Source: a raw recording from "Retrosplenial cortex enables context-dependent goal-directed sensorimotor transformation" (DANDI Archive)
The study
Thirsty head-fixed mice learn to lick for water within 1 s of a 3 ms whisker deflection, but only during one of two background noises, alternating every 20 trials; licking after a 10 ms tone is always rewarded. It asks how context changes cortical activity from sensation to movement.

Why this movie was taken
One of many task recordings, not chosen for content. Awake mouse RD049, left dorsal cortex through cleared skull, widefield; single cells unresolved. GCaMP6f in layer 2/3 excitatory neurons is inferred (file says GFP); brighter means more population calcium, but blood volume also alters brightness. One dF/F panel, black -1.8% to white +3.8%, minus each pixel's 25th percentile; no haemodynamic, motion or bleaching correction. Anterior right, lateral up, midline at bottom; top right corner is outside the brain and can flicker. Approximate positions (x, y %): whisker S1 (36,42), whisker S2 (34,26), tongue/jaw M1 (74,52), whisker M1/M2 (70,81), retrosplenial (43,90). Pixels 27.8 µm; 15 raw frames averaged per 0.15 s frame. Brown noise, whisker not rewarded: deflections 2.9 s (lick ~3.3), 12.0 s (lick ~12.5) and 29.6 s (lick after clip); no-stimulus trial 20.7 s (no lick response). No water; other movements unlisted.

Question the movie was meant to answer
Does cortical brightness change around whisker deflections, licks and the no-stimulus trial, where and when?

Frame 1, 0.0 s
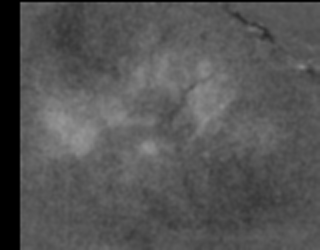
The dorsal cortex of this awake mouse is in ongoing, patchy activity before any stimulus, with the first whisker deflection still about 3 s away. The signal presumably comes from GCaMP6f in layer 2/3 pyramidal cells, which brightens as calcium enters spiking neurons, so each patch pools thousands of cells and their processes. Deflecting a whisker normally drives brainstem, then thalamus, then whisker S1 and S2. These areas excite whisker motor cortex, and tongue/jaw motor cortex helps drive licking. The experiment asks how background noise changes that route. Here brown noise means the whisker earns no water, so a lick would be a false alarm.

At this moment a posterior patch, probably visual or neighbouring parietal cortex, is raised. So are a patch between whisker S1 and tongue/jaw M1, possibly forelimb or orofacial somatosensory cortex, and a small spot medial to whisker S1. Whisker M1/M2 and the posterolateral cortex are comparatively low, and whisker S1 is not selectively active. Such patterns could reflect spontaneous cortical fluctuations or unlisted movements of the face, whiskers or limbs. The dark oblique streak beside the anterior patch is probably a surface vessel; because blood absorption is uncorrected, modest differences need not be neuronal.

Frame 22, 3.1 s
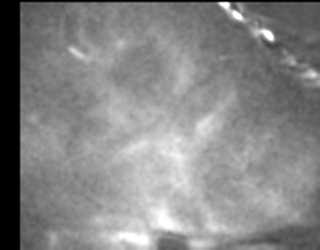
Whisker S1 and S2 probably respond to the deflection first, and much of the dorsal cortex then brightens before the lick at about 3.3 s. At 3.0 s, in the first frame after the deflection, two small foci about 0.6% brighter than their surroundings stand out at whisker S1 and at lateral S2, the two areas that touch excites first in other mice (PMC8285666). The S1 focus was already growing at 2.7 s, so spontaneous activity contributes. By 3.1 s a broad rise engulfs both, strongest in the central sensorimotor cortex, probably the limb and trunk areas, and beside the midline near retrosplenial cortex, while tongue/jaw M1 rises modestly.

The mouse was probably starting to move its body or prepare a lick; in a delayed licking task, widespread activity after the whisker stimulus largely follows such movements (PMC8285666). Sharp bright and dark bands at the brain's edge, vessels and midline suggest the brain also shifted, so part of the rise is probably not calcium.

Before the stimulus, patches came and went. Central sensorimotor cortex brightened on its own at 0.2–0.6 s, and at 1.5 s a spot in whisker M1/M2 and one between S1 and S2 rose together, perhaps with spontaneous whisking.

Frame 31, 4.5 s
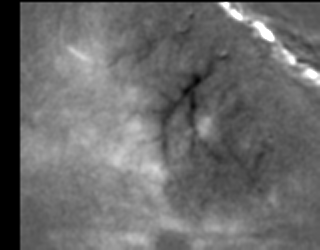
Licking coincides with the strongest cortical activity of this trial. At 3.3 s the probable limb and trunk sensorimotor cortex peaks in two merging patches, while a separate spot lights up between S2 and tongue/jaw M1, perhaps orofacial somatosensory cortex. Tongue/jaw M1 itself rises little. This pattern suits body and face movement accompanying the false-alarm lick better than a focal whisker response.

The rise fades by 3.9 s, with posterior cortex dimming first. A weaker one follows at 4.1–4.2 s, reaching the medial edge of whisker S1. Coming over 1 s after the deflection, it probably reflects further movement or feedback from it rather than the stimulus.

By 4.5 s frontal and central cortex has dimmed while posterior cortex is raised. The darkest lines form a branching tree, probably surface arteries dilating after the activity. Elsewhere in cortex, such blood flow lags neurons by about a second, so added absorption, as well as falling calcium, could explain the dimming.

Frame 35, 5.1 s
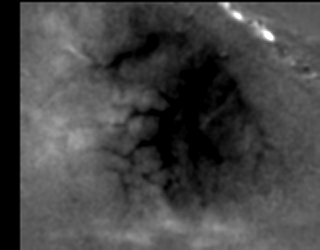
Blood flow now dominates the signal over frontal and central cortex, probably in response to the activity around the lick at about 3.3 s. The arterial tree noted at 4.5 s darkens steadily, first along its anterolateral trunk and two main branches, then in side branches toward whisker S1 and finer medial twigs. By 5.1 s the tissue between them is dark too, and a second branch crosses S2. These are probably middle cerebral artery branches dilating: active neurons and astrocytes relax arterial smooth muscle, and the extra haemoglobin absorbs light. Falling calcium may add to the dimming, but the branching pattern is not a neuronal map, so low S2 or tongue/jaw M1 signal here cannot be read as inhibition. The black limit of the display also exaggerates vessel width.

Brief patches still suggest neuronal activity: a central sensorimotor spot fades by 4.7 s, while one posteromedial to the arteries, probably trunk or parietal cortex, peaks then and fades by 5.0 s. Posterior cortex stays relatively bright.

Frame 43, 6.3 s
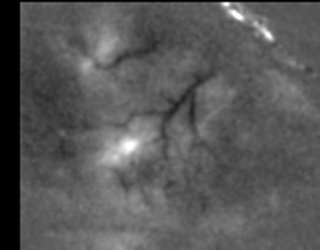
The vascular response first deepens, then largely lifts, and a new focal activation appears. Dark tissue between the arteries merges by 5.3 s, probably as dilation fills smaller vessels with blood. From 5.6 to 5.8 s the anterior and lateral territory recovers first, while medial branches stay dark. The midline cortex near retrosplenial dims by 5.6 s. By 6.2 s only narrow arteries remain dark. A drop of blood volume probably contributes, but lifting this much within about 0.4 s suggests that rising calcium helped too; the changed edge band also leaves movement possible.

At 6.3 s a bright patch appears medial to whisker S1, probably in trunk or hindlimb S1 or neighbouring parietal cortex, with weaker patches posterolateral to S2, perhaps in auditory cortex or S2's border. Such a focal rise within about 0.15 s fits synchronous population firing better than blood flow. No stimulus is listed here, so this is probably spontaneous activity or feedback from body movement, not a whisker response.

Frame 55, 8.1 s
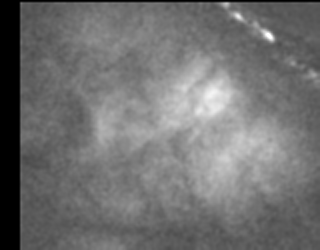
Orofacial sensory and frontal motor cortex become active almost together as the blood-related darkening clears, and activity then fills the face motor areas. A population anterior to whisker S1 and S2, probably orofacial somatosensory cortex, begins to brighten at 7.5 s and peaks as a broad patch at 7.8 s. A frontal patch between tongue/jaw M1 and whisker M1/M2 joins by 7.7 s, only about 0.15 s after the sensory onset. By 8.1 s the first sensory site has dimmed, and activity is strongest farther anterior, near tongue/jaw S1, with a broader rise over tongue/jaw M1 and frontal cortex. This near-synchrony suits a mouth or face movement, with motor drive and sensory feedback recruiting neighbouring areas, or a shared spontaneous input. No whisker deflection or lick is listed here.

Beforehand, the 6.3 s patch fades and central sensorimotor cortex darkens from 6.8 s, deepest at 7.2–7.4 s. This probably mixes another increase in blood volume with falling calcium. The dark pockets left at 7.8 s lie over the former patch and near a posterior spot active at 7.2 s, fitting delayed vascular responses. By 8.1 s the arterial tree is barely visible, probably because the arteries have narrowed again while rising calcium offsets absorption.

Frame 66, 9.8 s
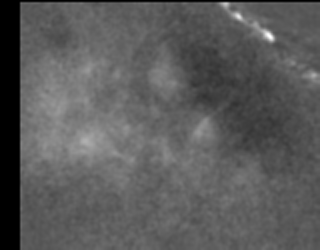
Cortical activity keeps shifting between frontal, posterior and central populations, with no listed whisker deflection or lick. Tongue/jaw M1 and its anterior edge peak at 8.4 s, extending the forward shift noted at 8.1 s. By 8.7 s a band posteromedial to whisker S1, perhaps parietal or visual cortex, joins them. The orofacial sensory area rises again by 8.9 s, posterior cortex flares at 9.2 s, and at 9.3 s a chain of patches crosses probable trunk and limb cortex, with a rise near retrosplenial cortex. Changes this fast suit synchronous firing, perhaps spontaneous waves or unlisted movement. The return to orofacial cortex argues against a single wave passing through.

Anterolateral cortex then dims, beginning by 9.2–9.3 s and darkest at 9.8 s, over the orofacial and tongue/jaw areas active about a second earlier. Falling calcium probably starts the dimming and delayed blood inflow deepens it. Unlike at 4.5–5.1 s, no dark arterial tree appears, so the vascular share is less certain.

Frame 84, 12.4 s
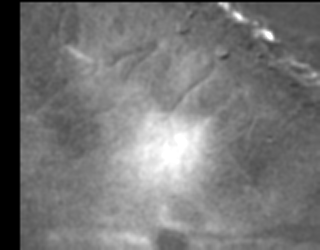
After the second deflection at 12.0 s, whisker S1 and S2 fire first and central sensorimotor cortex then activates strongly, just before the lick at about 12.5 s. At 12.2 s two foci about 0.5–0.6% above their surroundings appear within about 0.15 mm of the S1 and S2 foci seen at 3.0 s. Neither site stands out at 12.0 s, so this fits touch-evoked input to both areas. By 12.3 s a rise over probable limb and trunk cortex overtakes them, peaking by 12.4 s and again suggesting body movement or lick preparation, while tongue/jaw M1 stays low. Paired bright and dark vessel edges and bands at the midline show the brain also shifted, but a broad central patch is harder to explain by motion alone.

Earlier, the orofacial sensory patch re-emerges by 10.1 s and tongue/jaw M1 with adjoining frontal cortex joins at 10.2 s, with no listed lick. Both wane by about 11.4 s, perhaps as facial movement and its feedback end. This quick reversal of the 9.8 s dimming makes blood a less likely main cause of it. At 11.6–11.7 s whisker S1 itself brightens moderately before the deflection, perhaps from spontaneous activity or whisking, then fades.

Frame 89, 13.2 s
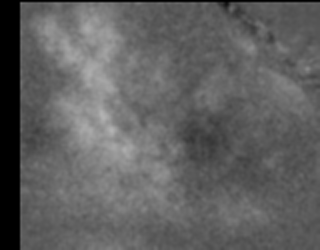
Central sensorimotor cortex stays strongly active through the lick at about 12.5 s, then falls quiet as activity moves to posterior cortex. At 12.6 s the patch resolves into two foci, probably neighbouring limb and trunk populations. It fades by 12.9 s and is almost gone by 13.1 s, as expected if firing dropped and GCaMP6f calcium signals decayed. Tongue/jaw M1 stays low throughout, so as in the first trial, this false-alarm lick comes with central activity rather than a clear tongue-motor focus.

Two posterolateral patches appear at 12.9 s, perhaps in auditory or lateral visual cortex. By 13.2 s a weaker band reaches from there along the posterior and medial borders of whisker S1, probably through parietal cortex. The brain-edge band, bright until 13.1 s, reverses as the band forms, suggesting the brain shifted again; the posterior activity may be movement feedback or a spontaneous wave. A dark pocket at the former patch's anterior edge may be early blood inflow plus falling calcium.

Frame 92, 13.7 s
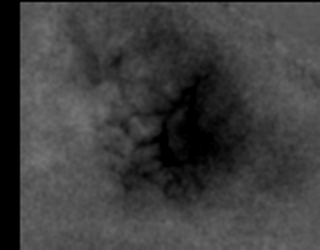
The vascular response to the lick-related activity is now under way, about a second after central sensorimotor cortex began firing strongly at 12.4 s. The pocket at the former patch's anterior edge deepens by 13.3 s. By 13.5 s the same two arterial branches seen at 4.5–5.1 s stand out, with a side branch toward whisker S1; by 13.7 s they merge with the dark tissue around them, and further dark branches appear near S2. The return of the same tree at a similar delay after another false-alarm lick supports arterial dilation, with added haemoglobin absorbing light. Here diffuse darkening precedes the sharp tree, so falling calcium or filling of small vessels probably contributes first.

The posterior band breaks up by 13.5 s, suggesting brief population activity, though motion may have contributed. Tongue/jaw M1 and S2 darken within the vascular territory, which cannot be read as inhibition, while whisker M1/M2 and retrosplenial cortex change little.

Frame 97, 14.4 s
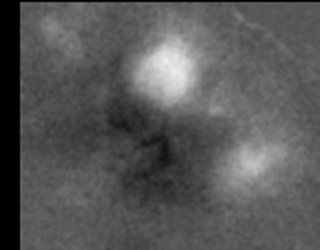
Two distant cortical populations fire together again while the post-lick vascular darkening clears, as they did at 7.7 and 10.2 s. The orofacial sensory area brightens faintly at 14.0 s and strongly by 14.1 s. A frontal patch joins it at 14.1 s, centred over the anterolateral motor cortex (ALM), which is needed for planned licking in other mice (PMC8285666). Both pause at 14.3 s, then strengthen and broaden by 14.4 s. This shared rhythm suggests coupled sensory and motor populations, perhaps through direct corticocortical connections or a common input. Repeated mouth, face or whisker movements could drive both, as could spontaneous activity; no deflection or lick is listed. Whisker S1 stays dark, so this is not a whisker response. A posterolateral patch, perhaps auditory cortex, peaks at 14.1 s but does not join the second rise.

The dark territory spreads posterolaterally at 13.8 s, then recovers mainly from its anterior and lateral parts, leaving medial branches, much as at 5.6–5.8 s. Falling blood volume probably contributes, but the focal patches rise too fast and locally for that alone.

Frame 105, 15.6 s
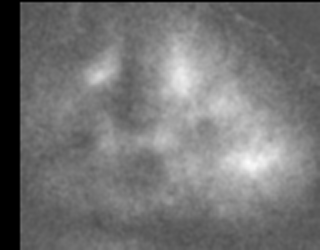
Orofacial sensory cortex and ALM fire in further bursts, the last the strongest so far, which supports the coupling suggested at 14.4 s. The first sensory site empties by 14.7–14.9 s while activity moves through tongue/jaw S1 and M1 and ALM stays partly active. The sensory area fires again at 15.2 s with little added in ALM; after central cortex brightens at 15.3 s, both jump together within about 0.15 s at 15.5 s, reaching the display's white limit. The sensory focus moves forward from S2's anterior border between these bursts, and the frontal one moves from near whisker M1/M2 into ALM. A sensory burst 0.3 s before the joint one could mean sensory cortex excites motor cortex, but the joint jump suits a shared input equally well. Intervals of roughly 0.3–0.8 s suggest irregular bouts, perhaps of unlisted face or whisker movement.

By 15.6 s the peaks decline as activity spreads through tongue/jaw M1 and central cortex, and a small patch at S2's posterior border strengthens. Whisker S1 stays relatively low.

The post-lick darkness largely lifts within about 0.15 s, by 14.8 s. Returning arterial tone may contribute, but so abrupt a change probably needs rising central calcium too, or some brain motion.

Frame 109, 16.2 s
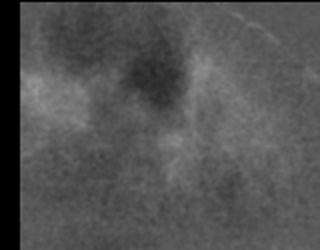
The coupled orofacial sensory and frontal motor populations stop firing almost together, and weaker activity appears in posterior cortex. Both stay strong at 15.8 s, with the sensory patch broader, then drop sharply by 15.9 s and are nearly gone by 16.1 s. Their shared ending, like their shared onsets, supports a common drive or reciprocal excitation, perhaps at the end of a face or whisker movement. The pace fits GCaMP6f calcium decaying after firing falls.

A posterolateral population, probably in visual cortex, is faint at 15.9 s and clear by 16.1 s. Posterior cortex also brightened at 8.7 s, but frontal cortex was still active then, and the patches at 12.9 s lay nearer auditory cortex, so a fixed front-to-back sequence is not established.

A dark pocket appears between S2 and the orofacial focus at 16.1 s and deepens by 16.2 s, over the area active since about 14.1 s. Delayed blood inflow probably adds to falling calcium there, although no arterial tree is visible. Another dark area lies posterolateral to S2, so neither can be read as inhibition.

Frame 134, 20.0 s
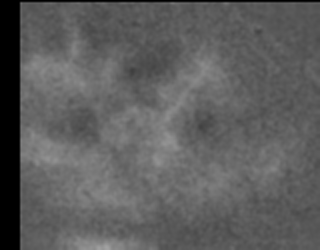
Cortical activity rebuilds from near quiet in two episodes, with no listed deflection or lick. By 16.8 s the posterior patch has darkened. At 17.4 s central sensorimotor cortex brightens, with weaker frontal and S2 patches, and by 17.6 s the orofacial sensory area joins; this episode fades by 18.4 s. At 18.6 s orofacial sensory cortex and ALM then rise within the same 0.15 s frame, together with patches around whisker S1. Their simultaneous start supports a common drive and weakens the idea that sensory cortex always leads. At 18.8 s whisker S1 forms a dark gap inside a ring of active areas.

By 19.2 s S2 and probable visual cortex dominate. S2 reaches about 2.4%, close to where it brightened after the earlier deflections, but without a clear S1 focus, so this is probably feedback or spontaneous activity rather than touch relayed through S1.

By 20.0 s most patches have faded, after a brief return of orofacial activity at 19.7 s, and a retrosplenial band has appeared. Dark pockets lie over or beside formerly active orofacial, central and posterior sites, probably from falling calcium plus delayed blood inflow. Such ongoing activity will complicate reading the no-stimulus trial at 20.7 s.

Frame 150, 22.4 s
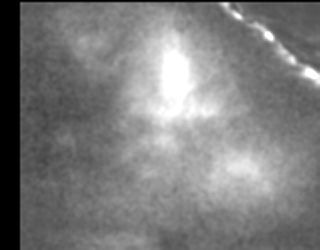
Central sensorimotor cortex activates around the no-stimulus trial without any whisker deflection or lick response. Its probable limb and trunk populations brighten from 20.3 s and peak at 20.6 s, before the trial time, so the trial cannot have started them. At 20.7 s they are already slightly weaker, and a posterolateral patch, perhaps auditory cortex, joins. Both largely fade by 21.1 s. So the central activity seen around the earlier false alarms needs neither stimulus nor lick; spontaneous activity or body movement could produce it.

At 21.3 s almost the whole dorsal cortex dims within about 0.15 s, probably from falling calcium plus a widespread change in blood volume. By 21.9 s the darkness is deepest over a visual area active at 21.1 s. Meanwhile, from 21.4 s, a small spot lights up in medial whisker S1, perhaps during whisking or self-touch, showing that focal S1 activity occurs without a deflection.

Orofacial sensory cortex and ALM then jump up together at 21.9 s, and the sensory focus reaches the white limit by 22.1 s and broadens by 22.4 s, supporting their coupling. Facial movement is plausible; the brain edge brightens only by 22.4 s, when motion may add to the signal.

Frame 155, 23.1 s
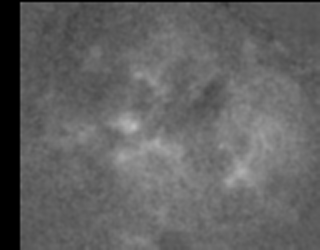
Activity spreads from the face-related network into central sensorimotor cortex, in one of the strongest bursts so far, over 1.5 s after the no-stimulus trial and with no deflection or lick listed. By 22.5 s the orofacial sensory focus has dropped from its peak and shifted forward, and its frontal partner has blurred. Probable limb and trunk areas now reach the white limit, with a lobe in medial whisker S1. The centre shifts slightly medially by 22.6 s and fades by 22.9 s. Recruitment within about 0.15 s fits one population exciting the next or a body movement joining a facial one. The brain-edge band reverses from bright to dark meanwhile, so motion probably contributes.

Small spots outlast the burst at 23.1 s in medial whisker S1 and frontal cortex, so whisker S1 can be strongly recruited without a deflection, perhaps by whisking or self-touch.

Behind the orofacial focus, a pocket becomes darker than its surroundings by 22.6–22.8 s while still above baseline. It follows that focus's onset at 21.9 s by about 0.8 s, so falling calcium and early blood inflow both fit; no arterial tree is visible yet.

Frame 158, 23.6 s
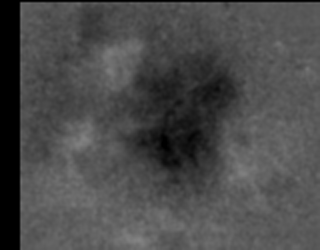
Blood flow is probably rising into the cortex that fired in the 22.5 s burst, about a second later and without any listed deflection or lick. From 23.3 s darkness extends from behind the former orofacial focus into central sensorimotor cortex. By 23.4 s a second dark area between whisker S1 and S2 joins it, and by 23.6 s two medial branches reach the display's black limit. The same territory and a similar delay as after both false-alarm licks suggest that the vascular response follows strong central activity and needs no lick. Weaker central bursts at 9.3 and 20.6 s left far less darkness, so burst strength, or the movement accompanying it, also matters. Falling calcium probably contributes, as the darkness is again diffuse before branches sharpen.

Local activity continues meanwhile. The medial whisker S1 spot and its trunk or parietal neighbours fade by 23.4–23.6 s, while a posterior patch, perhaps visual cortex, persists. Whisker S2 brightens by 23.6 s, having been dim 0.15 s earlier. With no matching S1 rise, this suggests spontaneous activity or feedback rather than touch, as at 19.2 s.

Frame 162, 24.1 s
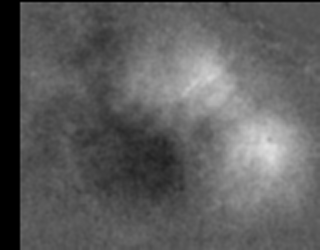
The coupled orofacial sensory and frontal motor populations fire together again, with no listed deflection or lick. Frontal cortex leads this time: a diffuse rise near whisker M1/M2 at 23.9 s gives way by 24.0 s to a focus just anterior to tongue/jaw M1. Orofacial sensory cortex flares only by 24.1 s, spreading back toward S2. As at 17.4–18.8 s, motor activity comes first, which suits facial movement followed by sensory feedback, though a shared input with different delays remains possible.

The vascular darkening meanwhile lifts from its anterolateral part first, as after both licks. A band along whisker S1's anteromedial border brightens briefly at 23.9 s, perhaps a local calcium rise revealed as blood volume falls. Probable trunk cortex stays dark, and the darkness spreads posteriorly by 24.1 s, perhaps because the blood response persists there while calcium stays low.

The bright streak within the orofacial patch is probably a vessel narrowing or shifting, not neurons. The S2 and posterior patches fade, suggesting brief local activity.

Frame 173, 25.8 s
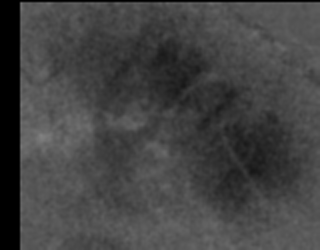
The coupled orofacial sensory and frontal motor populations fall silent, flare once more with central cortex, and then darken, with no listed deflection or lick. The orofacial focus narrows forward by 24.4 s, and both populations are nearly gone by 24.6 s. Frontal activity returns at 24.8 s as patches between tongue/jaw M1 and whisker M1/M2. At 25.1 s it peaks as a sharp ALM focus, while central sensorimotor cortex and the area near tongue/jaw S1 brighten with it; by 25.2 s the ALM focus is gone and central activity wanes. Midline cortex near retrosplenial brightens weakly from 24.4 to 24.9 s. Meanwhile the darkness left by the 22.5 s burst shifts over whisker S1, then mostly clears by 25.2 s.

At 25.5 s central cortex breaks into small foci, one stretching toward orofacial cortex and one farther forward, probably distinct limb and face populations.

By 25.8 s two dark territories cover S2–orofacial cortex and frontal motor cortex. They largely match the sites active at 24.1–25.1 s, so delayed blood inflow is probable alongside low calcium. The orofacial streak stays bright even in dark tissue, supporting a vessel.

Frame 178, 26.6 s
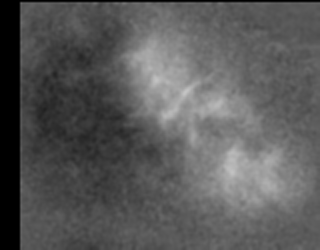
The coupled orofacial sensory and frontal motor populations fire again, this time after brief posterior and whisker S1 activity, with no listed deflection or lick. Small foci in medial whisker S1 and posterior cortex, probably visual or parietal, sharpen by 26.1 s. The S1 spot then fades, while the posterior one peaks at 26.3 s. In that same frame the orofacial area and, more weakly, frontal cortex rise out of the dark; the orofacial focus is the stronger until 26.4 s. By 26.6 s, activity extends past lateral tongue/jaw M1 to frontal foci between tongue/jaw M1 and whisker M1/M2. The two start within about 0.15 s of each other here, whereas frontal cortex led at 24.0 s, so a fixed one-way route is unlikely; facial movement or a shared drive fits better.

The dark pocket lateral to tongue/jaw M1 persists until 26.4 s, then brightens within about 0.15 s, probably because local calcium outweighs remaining blood absorption. The orofacial streak brightens equally abruptly, making the vessel narrowing suggested at 24.1 s less likely than a shift. Posterior cortex and whisker S1 darken, probably mainly from falling calcium.

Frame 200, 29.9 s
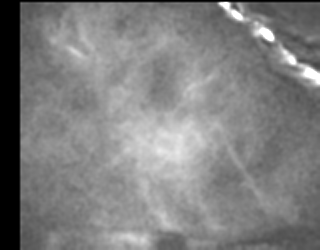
Whisker S1 and S2 respond to the third deflection at 29.6 s, and central sensorimotor cortex then activates before any lick. At 29.7 s foci about 0.6% above their surroundings appear at the same S1 and S2 sites as at 3.0 and 12.2 s, again in the first frame after the deflection. Three repeats at one place and delay make touch-evoked firing the best explanation. By 29.9 s much of the dorsal cortex is raised and the foci blend in, with probable limb and trunk areas strongest. This resembles 3.1 and 12.4 s and probably reflects body movement or lick preparation, although similar bursts came without deflections. Bright edges on the brain margin, vessels and midline show that the brain shifted, which probably inflates the broad rise.

This time the face network was already active: orofacial sensory cortex flares at 29.4 s with tongue/jaw M1, which is still raised at 29.9 s, so that activity did not start with the stimulus. Earlier, orofacial sensory and frontal motor populations peak together at 26.7–26.9 s and co-activate at 28.7–28.8 s, again supporting coupling. Posterior, central and frontal cortex brighten at 27.2–27.6 s, and a focus medial to whisker S1, probably trunk or parietal cortex, stays active from 28.1 to 29.3 s. By 29.3 s a dark pocket lies behind the faded orofacial patch, probably from falling calcium plus blood inflow.

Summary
Layer 2/3 pyramidal populations across this mouse's dorsal cortex probably fire in repeated, spatially organised bursts, which GCaMP6f reports as calcium, while blood flow follows and absorbs light. Each whisker deflection is followed by small, brief foci in whisker S1 and S2 (3.0, 12.2, 29.7 s), which larger activity overtakes within about 0.15 s. Central sensorimotor cortex, probably limb and trunk areas, activates next (3.1–3.3, 12.3–12.6, 29.9 s), but also before any stimulus (0.2–0.6 s), around the no-stimulus trial (peak 20.6 s) and, very strongly, at 22.5 s with no listed event. Orofacial sensory and frontal motor populations, often over anterolateral motor cortex (ALM), co-activate, as at 7.7, 10.2, 14.1–15.8, 18.6, 21.9–22.4, 24.1, 26.7 and 28.8 s, perhaps during facial movement. After the strongest central bursts, darkness spreads through the same territory about a second later. A branching arterial tree is clearest at 4.5–5.1 and 13.5 s, probably showing dilation and added haemoglobin alongside falling calcium; a GFP control mouse, whose marker ignores calcium, darkens along a similar tree after a lick. Whisker events therefore fall on an active cortex whose recent firing also shapes the blood signal.

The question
Largely yes for where and when, less so for why. In the first frame after all three deflections, whisker S1 and lateral S2 rise about 0.6% above their surroundings at the same sites; the S1 rise in the first trial had begun before the deflection. Brightness then rises mainly in central sensorimotor cortex, before the licks at about 3.3 and 12.5 s and before any lick in the third trial. Activity continues through the first two licks, then gives way to vascular darkening. Tongue/jaw M1 rises modestly at most in the first two trials and was already active before the third deflection. The no-stimulus trial also shows central activity, but it peaks before trial time and lacks the paired S1 and S2 foci. With few trials, brain shifts and unlisted movements, the movie cannot separate lick preparation from body movement, and it includes no rewarded-context trials for comparison.

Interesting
1. Orofacial sensory and frontal motor cortex repeatedly rise and fall together (14.4 s). With the cortex-wide mean removed, their signals correlate at about 0.55 with no consistent delay, against about 0.1 in the GFP control mouse. Frontal cortex led at 24.0–24.1 s, but most onsets fall within one frame. This could mean reciprocal coupling or a shared drive during facial movement. I am fairly confident of the co-activation, but not of the direction. Face video with faster imaging, then silencing either area, would test it.

2. The vascular darkening resembles that after false-alarm licks when it follows the 22.5 s burst, which has no listed lick, yet weaker central bursts at 9.3 and 20.6 s leave far less. It may track strong central activity, or the movement with it, rather than licking. Confidence is moderate, because calcium and blood are mixed. Haemoglobin imaging or isosbestic correction, with vessel diameters, would test this.

3. The paired S1 and S2 foci look touch-evoked: another recording of this mouse shows rises at the same sites after a deflection without a lick, and the GFP control shows none. Yet medial S1 (22.5–23.1 s) and S2 (19.2, 23.6 s) also brighten without a deflection, S2 without a matching S1 focus, so whisking, self-touch or feedback can recruit each area alone. Confidence is moderate to high for the evoked pair and lower for the causes of the rest. Averaging many deflections with whisker video, and silencing S1, would separate these.

